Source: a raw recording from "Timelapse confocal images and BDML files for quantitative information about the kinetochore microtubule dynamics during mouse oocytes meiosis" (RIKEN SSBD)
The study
The authors ask how Aurora B/C kinase and the phosphatase PP2A-B56 regulate the attachment of kinetochores to microtubules during meiosis I in mouse oocytes.

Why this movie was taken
It is one of a series of live oocytes filmed to follow kinetochores and chromosomes in an experiment with the Aurora B/C inhibitor AZD1152. Green is mEGFP-CENP-C (kinetochores); red is H2B-mCherry (chromosomes). Microtubules are not labelled. The archive labels every oocyte in the series as AZD1152-treated, but untreated controls may be included, so this oocyte's treatment is unconfirmed; dose and time of addition are unknown. Each frame is a maximum projection of 17 planes 1 µm apart, so depth is lost. The field is about 30 µm wide (0.059 µm per pixel) and does not show the whole oocyte. There are 121 time points, joined from 4 consecutive segments; the interval and real times are unknown. File order was reversed so that the movie should run forwards (inferred). The field seems to be re-centred during imaging: sudden whole-field shifts are probably not chromosome movement, and chromosomes can leave the imaged volume. Contrast is fixed, with no registration or bleaching correction; faint speckle is noise.

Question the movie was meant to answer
How do the kinetochores and chromosomes of this oocyte move and change arrangement over the recording?

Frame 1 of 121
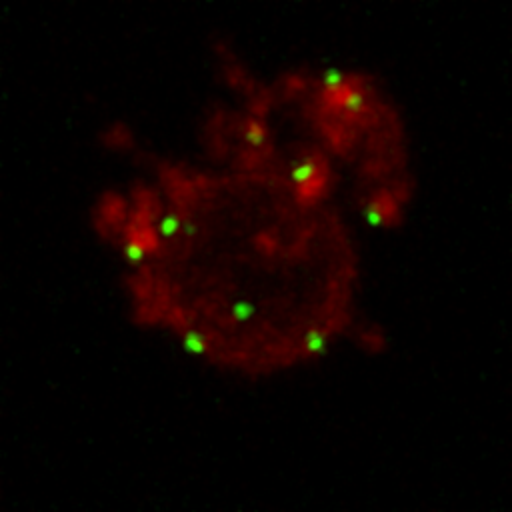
This mouse oocyte is preparing for, or just entering, meiosis I, when its 20 bivalents (paired homologous chromosomes joined by crossovers) must attach to a spindle. CENP-C marks the inner kinetochore at each centromere, and H2B marks the chromatin. Normally the nuclear envelope breaks down, the chromosomes condense, and microtubules assemble a bipolar spindle without centrioles. Each homologue's two sister kinetochores then act together, and the bivalent is stretched toward opposite poles. Early attachments are often wrong. From other work, Aurora B/C destabilises them by phosphorylating outer kinetochore proteins, while PP2A-B56 opposes this and lets attachments stabilise. AZD1152 would tip that balance, but whether this oocyte received it is unconfirmed.

The oocyte still looks like late prophase I. Its chromatin is diffuse and unresolved into bivalents, and much of it forms a shell roughly 13 µm across around a dim, round core, probably the nucleolus, as in fully grown germinal-vesicle oocytes. CENP-C lies in only about ten or eleven foci, far fewer than the 40 sister-kinetochore pairs expected. Many foci sit against dense H2B patches, so centromeres are probably clustered at heterochromatic chromocentres, although some may lie outside the imaged depth or overlap in projection. The nuclear envelope is unlabelled, so its breakdown cannot be judged directly, and nothing yet suggests spindle-driven order.

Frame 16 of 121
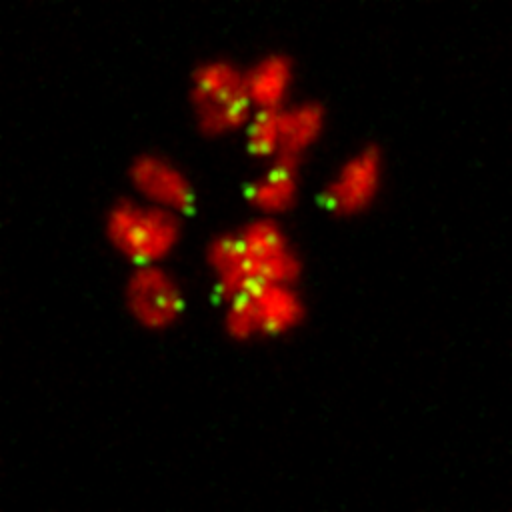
The oocyte has resumed meiosis and entered early prometaphase: its chromatin has condensed into separate chromosome bodies. The chromatin shell was still intact at frame 5 and collapsed within one interval, by frame 6, leaving a compact, bright H2B mass where the dim core had been. This supports the nucleolus interpretation and suggests that the nucleolus dissolved as the nuclear envelope broke down, probably through Cdk1 activation. Condensation then proceeded more gradually, with threads shortening into dense bodies, several now isolated and probably single bivalents.

CENP-C foci rose from about eleven to roughly thirty as clusters split, so centromeres are separating from shared chromocentres rather than forming anew. Some pairs could be homologous centromeres or resolved sister kinetochores.

On several peripheral chromosomes, kinetochores sit at the end facing the group's interior. Microtubules assembling centrally could orient them this way, but it may be inherited from nuclear organisation. No plate or clear poleward stretching is visible, so stable bipolar attachment is not yet evident.

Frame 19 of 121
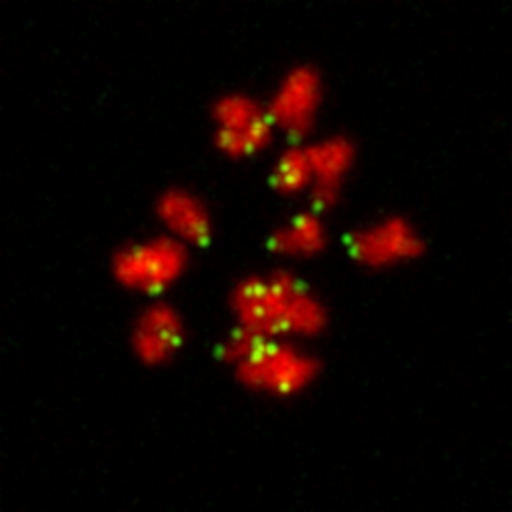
The oocyte remains in early prometaphase, with its chromosomes reorienting individually and no plate forming. The isolated chromosome at the edge of the group swings its arms through roughly 45°, while its paired kinetochores keep facing inward and barely change distance from the central bivalent. That pivot suggests the kinetochores are held, probably by microtubules, while the arms are pushed or drift. In other mouse oocytes, chromosomes gather around the early microtubule ball with arms outward and kinetochores inward, and this arrangement fits, although no microtubules are visible.

Centromeres continue to resolve. At the edge of the large cluster, two CENP-C foci move steadily from about 0.7 to 1.4 µm apart; they could be homologues starting to pull apart or centromeres of different bivalents. Beside the central bivalent, one focus of a close pair separates and now caps a narrow chromatin extension from a neighbouring chromosome, possibly under pull. The large cluster is also beginning to cleave. These local changes suggest unequal forces on individual chromosomes, rather than general bipolar tension.

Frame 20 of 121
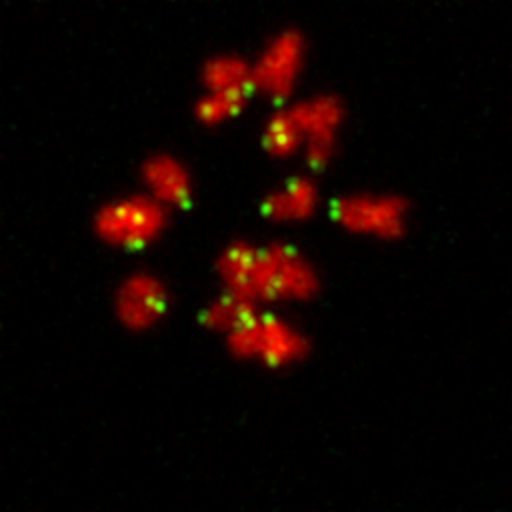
The oocyte remains in early prometaphase, with individual chromosomes turning and shifting slightly but none visibly committed to bipolar stretching. Nearly all chromosomes move together by about 2 µm, which is re-centring rather than transport, so only their relative movements matter biologically.

The isolated chromosome rotates roughly 15–25° more, its kinetochore pair turning with its arms, and its forked outer end now points away from the group. Its two kinetochores stay about 0.6 µm apart and side by side, so nothing is pulling them to opposite sides. The central bivalent's kinetochores also hold their roughly 2 µm spacing, but the bivalent shifts about half a micrometre toward the isolated one. The kinetochore capping the neighbouring narrow extension shifts the same way and slightly farther, which could reflect a local microtubule pull, though one interval cannot exclude drift.

Most peripheral kinetochores still face inward around a largely chromosome-free interior, consistent with chromosomes surrounding an unseen microtubule mass.

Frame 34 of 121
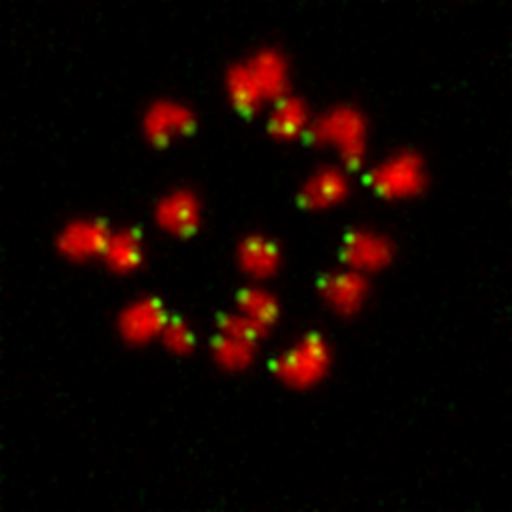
The oocyte has moved further into prometaphase: its shared chromosome masses have come apart into roughly 18–20 bodies, close to the expected 20 bivalents, now spread in an irregular ring. The large cluster opened first, by frame 25, and released a central bivalent and smaller side members by about frame 32. Spindle microtubules growing between the chromosomes probably push them apart, as in other mouse oocytes.

Most resolved bodies carry two CENP-C foci, supporting the view that each focus is one homologue's fused sister pair. In the formerly isolated chromosome, these widen from 0.6 µm to about 1.1–1.6 µm, yet both still face inward. A newly freed bivalent is bent into a U, with a kinetochore at each tip, as expected for telocentric mouse chromosomes.

This arms-out, kinetochores-in arrangement resembles the prometaphase belt, but the projection could equally hide a shell, and a few bivalents lie over the interior. Homologous kinetochores are separating without sustained stretching to opposite sides, so stable biorientation is not evident.

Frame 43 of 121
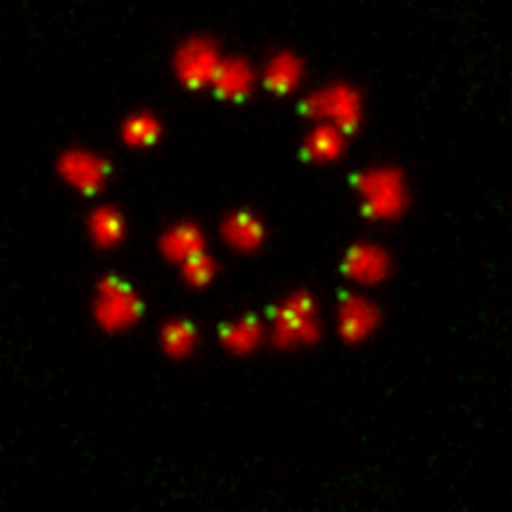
The oocyte's bivalents have sorted into a clearer prometaphase belt, their inward-facing kinetochores surrounding a wider chromosome-free space. I see 18 bodies; two carry three or four CENP-C foci and are probably overlapping pairs, which fits 20 bivalents. The lower cluster comes apart step by step: one member joins the belt, another drifts inward until it meets an interior bivalent around frame 41, their nearest kinetochores touching in projection, and a third reaches the belt by frame 43. The belt stays about 20 µm across, so bivalents are being redistributed around it rather than gathered into a plate. An expanding microtubule mass inside probably pushes arms outward while kinetochores keep contact with it.

On two bivalents opposite the interior group, homologous kinetochores spread from about 1 to 2 µm, possibly early pulling. Elsewhere pairs close or merge, probably by tilting into depth. If we view down the spindle axis, stretching along it would be hidden, so biorientation remains unresolved.

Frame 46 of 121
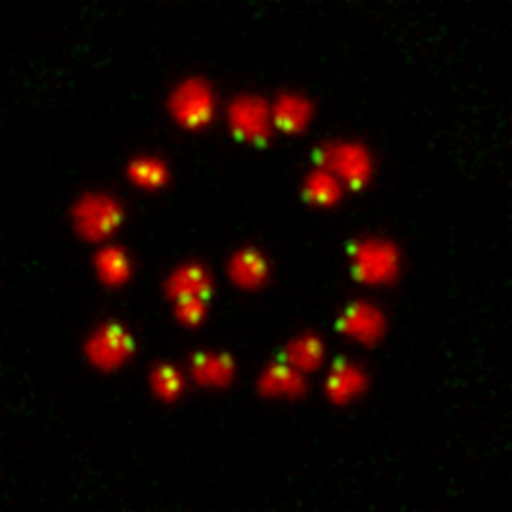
The oocyte remains in prometaphase, keeping its belt while individual bivalents adjust within it. Beyond the whole-field shift, the belt turns clockwise by roughly 4–5° as viewed and stays near its former width. A coherent turn suggests that the bivalents are mechanically linked, probably through the unseen microtubule mass, though whole-oocyte rotation could look the same.

The four-focus body begins to split into two overlapping bivalents, supporting the earlier count: 19 bodies are now distinguishable, with one three-focus body probably still hiding a pair. Elsewhere, neighbours slide apart or together by up to about 1 µm along the belt, while three bivalents stay inside it.

Kinetochore spacing does not increase together. One widely spread pair holds at about 2.8 µm, but both pairs that had spread to 2 µm narrow to about 1.1–1.3 µm, and another shrinks from about 1.6 to 0.8 µm, with the sharpest drops between frames 45 and 46. Tilting into depth or relaxation could explain this, so sustained biorientation remains unproven.

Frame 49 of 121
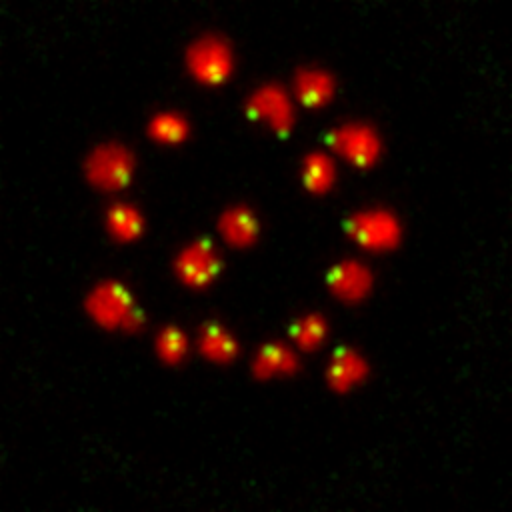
The oocyte stays in prometaphase, and its belt keeps turning without forming a plate. Apart from the whole-field shift, the belt rotates clockwise by about another 4–5° on average, but unevenly: one side advances while two bivalents on the opposite side mainly shift inward. That unevenness argues against whole-oocyte rotation as the only cause. Bivalents probably also slide individually on the unseen microtubule mass.

Two overlapping neighbour pairs separate by about 0.6–0.8 µm, whereas the two interior bivalents fold together in projection, with four CENP-C foci around one chromatin mass. The three-focus body extends a small chromatin lobe carrying one focus, strengthening the case that it hides the twentieth bivalent.

One bivalent bends into an arch as its kinetochores spread from about 1.3 to 2.1 µm, with a focus at each tip, suggesting pull on both homologues. Yet the widest pair narrows from 2.8 to 2.2 µm and others close, so kinetochore forces or tilts still vary between bivalents, without evidence of shared, stable biorientation.

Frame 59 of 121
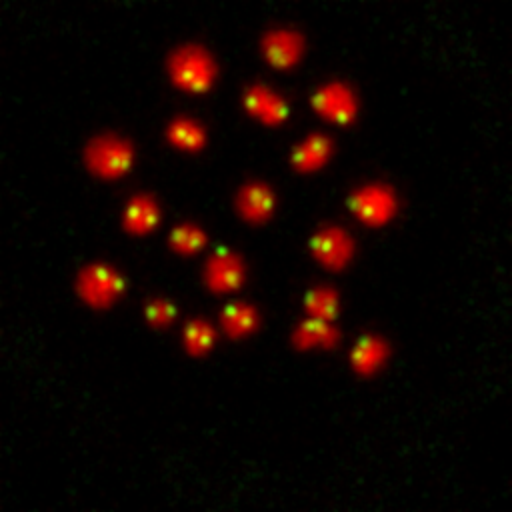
The oocyte remains in prometaphase, but its chromosome mix-ups have now resolved and its bivalents begin to share one direction. Twenty separate bivalents can be counted, nearly all with two resolved CENP-C foci, as expected if each homologue's sister kinetochores are fused. The small lobe separated from its larger neighbour, confirming a hidden twentieth bivalent. The folded interior pair parted by about frame 56, its smaller member moving toward the belt.

At frame 49 the lines joining paired foci pointed in many directions; by about frame 55, roughly 15 of 18 resolved pairs lie within 20° of one axis, and most still do. A developing bipolar spindle probably aligns them, although most larger peripheral bivalents still face both kinetochores inward and average spacing stays near 1.1 µm. The bent bivalent straightened into a rod with a kinetochore at each end. Its spacing rose from about 2.1 to 2.6 µm, then eased to 1.9 µm, consistent with fluctuating opposing pulls or tilt. A neighbour widened from about 0.7 to 1.2 µm along a different axis.

The belt now turns counterclockwise by very roughly 8°, unevenly and mostly after frame 54. This reverses the earlier drift, suggesting rocking of a loosely linked assembly rather than steady rotation. Some lower bivalents move inward without forming a plate.

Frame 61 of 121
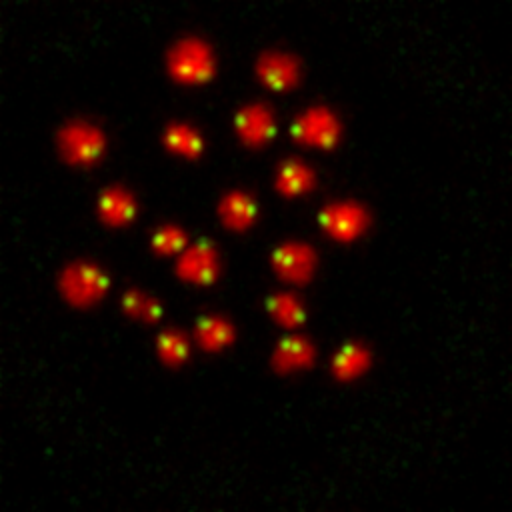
The oocyte is still in prometaphase with no plate, and its bivalents hold their shared axis. In about 15 of 20, the line joining the two CENP-C foci lies within roughly 25° of one direction, far more than random orientations would give and little changed since frame 59. That persistence fits a developing bipolar spindle, although both kinetochores of many peripheral bivalents still sit on the inward side.

Two small bivalents lengthen steadily along this axis, as if their homologues are being pulled apart: one pair widens from about 0.65 to 1.3 µm, the other from 1.2 to 1.6 µm, with thinner chromatin between. Untilting could contribute. An exception turns nearly 90° against the belt while its foci close from 1.2 to 0.8 µm, so its attachments may be changing.

After the whole-field shift, the belt turns clockwise by about 5°, unevenly, reversing again and supporting rocking.

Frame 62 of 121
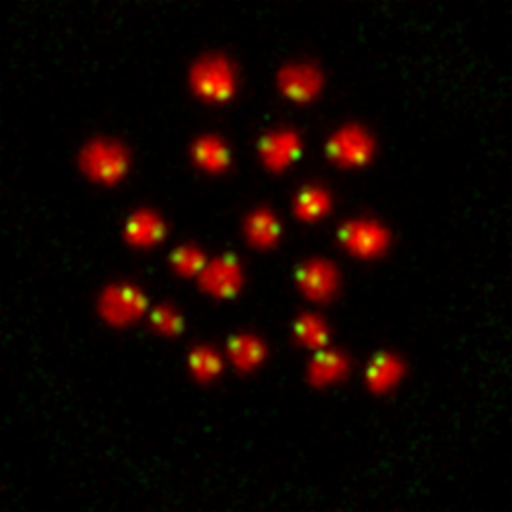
The oocyte stays in prometaphase: its bivalents keep a shared axis but do not yet hold steady tension along it. After the roughly 2 µm whole-field shift, about 15 of 20 CENP-C pairs still point within about 20° of one direction, supporting a developing bipolar spindle. Average pair spacing stays near 1.2 µm, while individual pairs change in opposite directions. The small bivalent that had reached 1.6 µm shortens to 1.3 µm and loses its thin waist, so its lengthening was not sustained; the other that had lengthened holds at about 1.3 µm. Elsewhere pairs widen, one from 0.6 to 0.95 µm. Fluctuating pulls or tilting could explain both.

One interior bivalent keeps its kinetochores about 1.9 µm apart across the common axis, so orientation is incomplete. A large peripheral bivalent moves inward, closing about 0.9 µm on its small neighbour. The group turns only about 2° counterclockwise, a slight reversal compatible with rocking, and no plate forms.

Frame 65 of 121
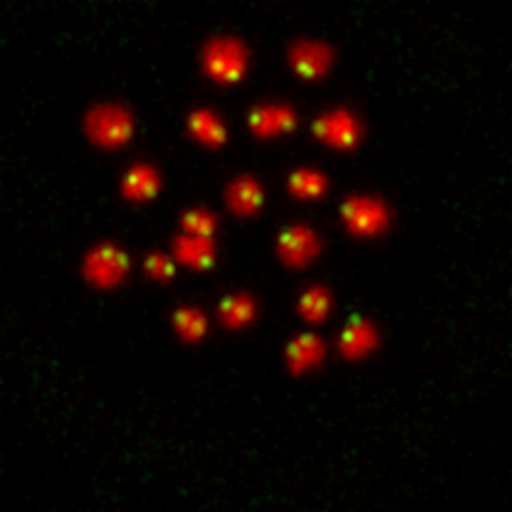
The oocyte stays in prometaphase, but its bivalents now turn together with their shared axis. The belt rotates clockwise by roughly 5°, mostly by frame 64, and the prevailing direction of the CENP-C pairs turns the same way by about 5–10°. At least 15 pairs still lie within about 20° of it. A developing spindle carrying its bivalents as it rocks would explain this, although rotation of the whole oocyte could too.

Individual bivalents also adjust. One small bivalent swings its kinetochores by about 30° into the common axis as they widen from 0.8 to 1.1 µm, and two neighbours elongate their chromatin along it, suggesting local opposing pulls. Other pairs close, and average spacing stays near 1.1–1.2 µm, so tension is not general.

Beside the interior bivalent lying across the axis, a small neighbour slides about 1 µm or more over its upper end. One CENP-C focus is probably hidden by this overlap, not lost. Another small bivalent moves inward from the belt, but no plate forms.

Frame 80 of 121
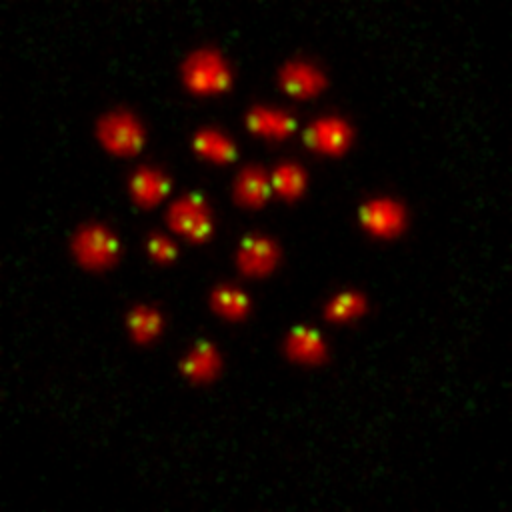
The oocyte stays in prometaphase: some bivalents appear to gain steadier opposing pull, while others still move freely around the belt. One bivalent lying along the common axis keeps its CENP-C foci about 2 µm apart, and a neighbour lengthens unevenly from about 1.3 to 1.9 µm, with a kinetochore near each end. Both fit stretching by a developing bipolar spindle. About 15 pairs still share that axis.

At the lower edge, one bivalent slides roughly 5 µm along the belt relative to the group, another follows by about 2 µm, and a small inner one moves out into the gap. Such independent travel suggests weak or lateral microtubule attachments and exceeds the slight overall clockwise drift. Two inner bivalents also overlap, then part.

Where a small bivalent overlaps the crosswise one, four foci now appear, confirming that the missing focus was hidden. The crosswise pair still spans about 1.8–2.1 µm, so orientation remains incomplete. The group widens laterally and no plate forms.

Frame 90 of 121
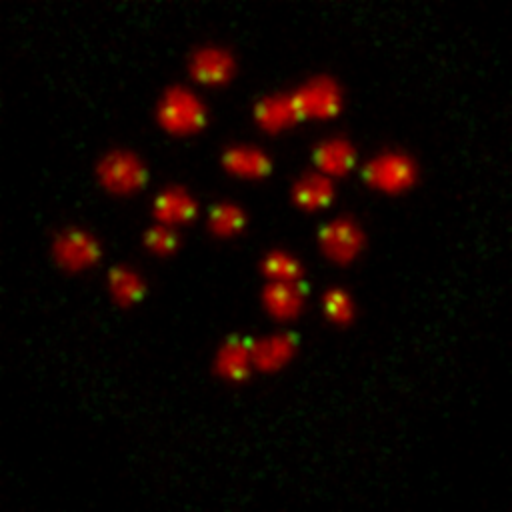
The oocyte's bivalents now appear to be coming under more general opposing pull, still in prometaphase. Average CENP-C spacing, long near 1.2 µm, rises to about 1.6 µm, with most pairs wider. The clearest is a lower bivalent whose kinetochores part progressively from about 0.9 to 2.7 µm along the common axis, as expected if its homologues are being drawn toward opposite poles. Untilting could account for part of this.

The upper belt slides counterclockwise by very roughly 20°, while several lower bivalents move the other way. Yet about 15 pairs keep nearly the same shared direction, which strengthens the case that a spindle sets that axis.

The crosswise bivalent separates from its small neighbour, travels about 7 µm past two others to the lower side, and only then turns most of the way toward the axis, suggesting that its attachments were replaced. It almost fades from view at frame 86 and is bright again at 87, so it probably dips to the edge of the imaged depth and its true path is longer than the projection shows. Another lower bivalent now lies across the axis. Bivalents remain scattered along the axis, without a plate, so alignment lags behind stretching.

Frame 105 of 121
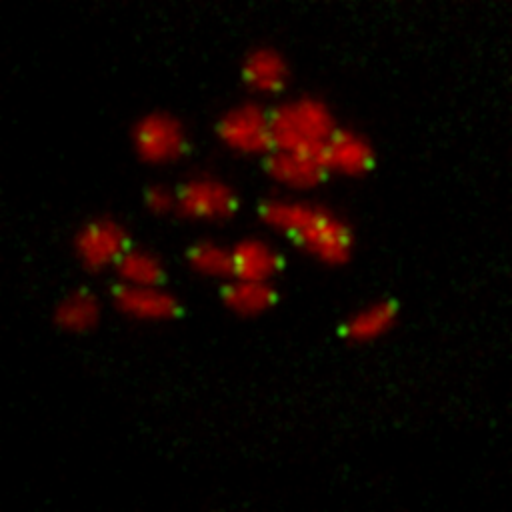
The oocyte's bivalents come under strong, shared bipolar pull, although they still form no plate. Average CENP-C spacing rises from about 1.6 to 2.7 µm, mostly after frame 97. Chromatin draws out between kinetochores that now often protrude beyond it, as expected when microtubules pull homologues apart while crossovers hold them together. The common axis persists, supporting bi-orientation of most bivalents. A tilted spindle settling flatter could contribute, but changes in chromatin shape suggest real stretching.

The clearest case is a small lower bivalent: its kinetochores part from about 0.6 to 3.4 µm, and after frame 97 it swings about 3 µm outward, ending some 7 µm from its nearest neighbour. Stretching therefore does not ensure alignment, and unequal poleward pulls may displace it.

The upper belt slides clockwise while a right-hand member moves inward, packing five bivalents together; others gather in smaller groups, still scattered over almost 20 µm along the axis. One lower-left bivalent dims around frame 101, shows two foci again at 103, then dims to one clear focus. It is probably drifting at the edge of the imaged depth, so its missing focus says little about attachment.

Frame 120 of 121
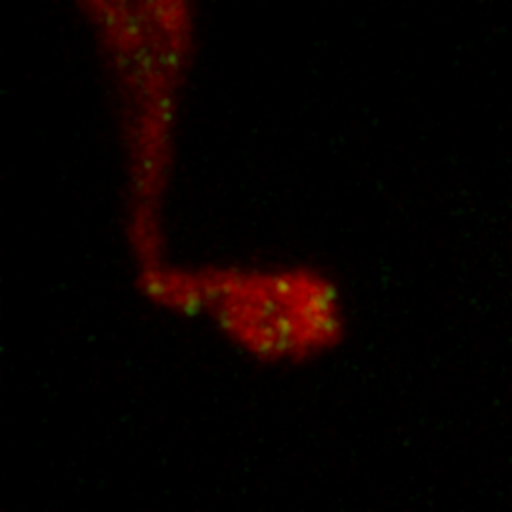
The oocyte enters anaphase I without ever forming a plate, and its chromosomes fail to segregate cleanly. Until frame 110 the bivalents stay stretched and scattered along the shared axis. By frame 111 homologues start to come apart: the small outlying bivalent splits into two bodies, each with one kinetochore at its outer end, and its CENP-C foci part from about 4.2 to 5.1 µm by frame 112. Several other bodies now show a single outward kinetochore, so disjunction is probably more widespread, although cohesin cleavage itself cannot be seen.

The separated chromosomes do not sort into two leading poleward sets, as in normal anaphase I. By frame 113 they have drawn into a compact, tangled mass with CENP-C foci spread through it. The mass elongates roughly along the former shared axis, and by frame 117 it is pinched to a narrow waist, with one body left outside. By frame 120 chromatin runs as a bent strand, about 2 µm thick, between a terminal mass and material leaving the field. Kinetochores lie along the strand, so whole chromosomes are probably trapped in it, not only trailing arms. A cleavage furrow or polar-body neck probably squeezes them, but no membrane is labelled. Aurora B/C inhibition, which in other mouse oocytes causes misalignment, attachment errors and premature segregation (PMC4534787), would fit but remains unconfirmed. Earlier stretching therefore did not guarantee proper bi-orientation.

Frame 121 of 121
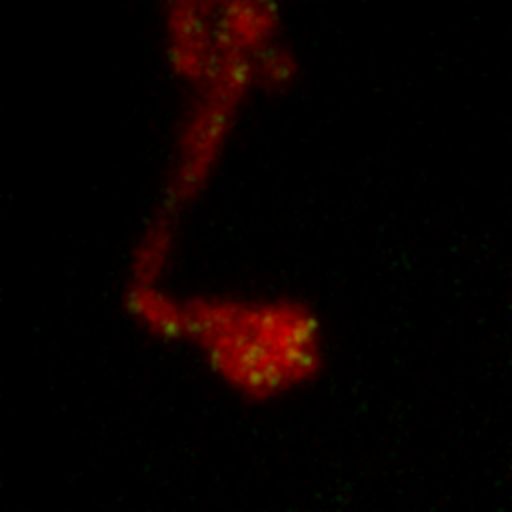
The oocyte's attempted division ends with two chromosome masses still joined, so it has begun to partition its chromatin without segregating it cleanly. The material that was leaving the field now shows itself as a second lobed mass with many CENP-C foci, which means kinetochores lie on both sides of the bridge as well as within it.

The strand swings by about 20° while the terminal mass turns the same way by 5–10°, sharpening the bend, yet the strand's visible length grows only about 8%. The two ends are therefore mostly shifting position, probably with the cell cortex or a polar body, although tilt could contribute. The strand keeps a width of roughly 1.5–2.2 µm and stays continuous, faintest between the bend and its middle, so it is not visibly being cut through. A body at the bend keeps one focus at each end, about 2.5 µm apart; it could be an unseparated bivalent or two chromosomes lying end to end.

At least one bivalent had already come apart, so tangled or wrongly attached chromosomes could hold the bridge together, as could homologues that failed to separate. Whether it breaks, or the cells remerge, is not recorded.

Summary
In meiosis I, microtubules capture the fused sister kinetochores of each homologue and pull the two homologues of a bivalent toward opposite poles, while crossovers resist. This oocyte began with diffuse chromatin around a probable nucleolus and about eleven CENP-C clusters (frame 1). Its chromatin shell collapsed between frames 5 and 6, then condensed, and clustered centromeres separated. By frames 34–43 the bivalents formed an irregular belt, arms outward and kinetochores inward, probably around an unseen microtubule mass, as in other mouse oocytes (PMC12457643). By about frame 55 most shared one axis, and by frame 59, 20 bivalents were countable. The belt rocked, and some bivalents travelled several micrometres. Mean kinetochore spacing rose from about 1.2 to 1.6 µm by frame 90 and 2.7 µm by frame 105, indicating growing bipolar tension. No plate formed. By frame 111 homologues began to separate, clearly in one outlying bivalent, but by frame 113 the chromosomes had drawn into a tangled mass, which elongated and was pinched by frame 117. At frame 121 two masses remained joined by a kinetochore-containing bridge. Real times are unknown.

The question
The movie answers it partly. The sequence of arrangements is clear: clustered centromeres (frame 1), separate bivalents in a belt (34–49), a shared axis with independent sliding (55–90), stretching without a plate (90–105), then homologue separation, compaction and bridged division (111–121). The progression from an intact prophase-like nucleus to division supports the inferred forward order. Attachment states remain inferred, because microtubules are unlabelled and projection hides depth and tilt; two bivalents faded at the edge of the imaged depth. Individual fates are lost in the tangled mass. Among three other oocytes of the series, one gathered its stretched bivalents more closely and separated them into two clean sets, while another ended its first division bridged and a third collapsed into one large and one small mass. Failed alignment and bridging would fit Aurora B/C inhibition, but all four carry the same treatment label, so no cause can be assigned. Speeds cannot be calculated.

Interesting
1. Shared orientation came well before general stretching, and stretching came without alignment (frames 55–105). A spindle may set bivalent direction before firm end-on attachment, while alignment needs something further. I am moderately confident; tilt could affect the spacings. Film labelled microtubules in 3D, and stain cold-stable fibres at matched stages.

2. One crosswise bivalent travelled about 7 µm and only then turned toward the axis (frames 80–90). It may have exchanged attachments, perhaps by lateral sliding. The path is fairly certain, apart from frame 86, when it almost left the imaged depth; the mechanism is not. Track kinetochores and microtubules at shorter intervals, with and without confirmed AZD1152.

3. Homologues began to separate (frames 111–112), yet the final bridge contains kinetochores, including a body with foci at both ends about 2.5 µm apart (frame 121). Separated chromosomes may have been tangled or wrongly attached, or some homologues may have remained joined. The one separation and the kinetochores are clear; what holds the bridge is a guess. Image a separase sensor and membrane, then test whether cutting cohesin with TEV protease (in Rec8-TEV oocytes) or severing the bridge by laser releases the masses.

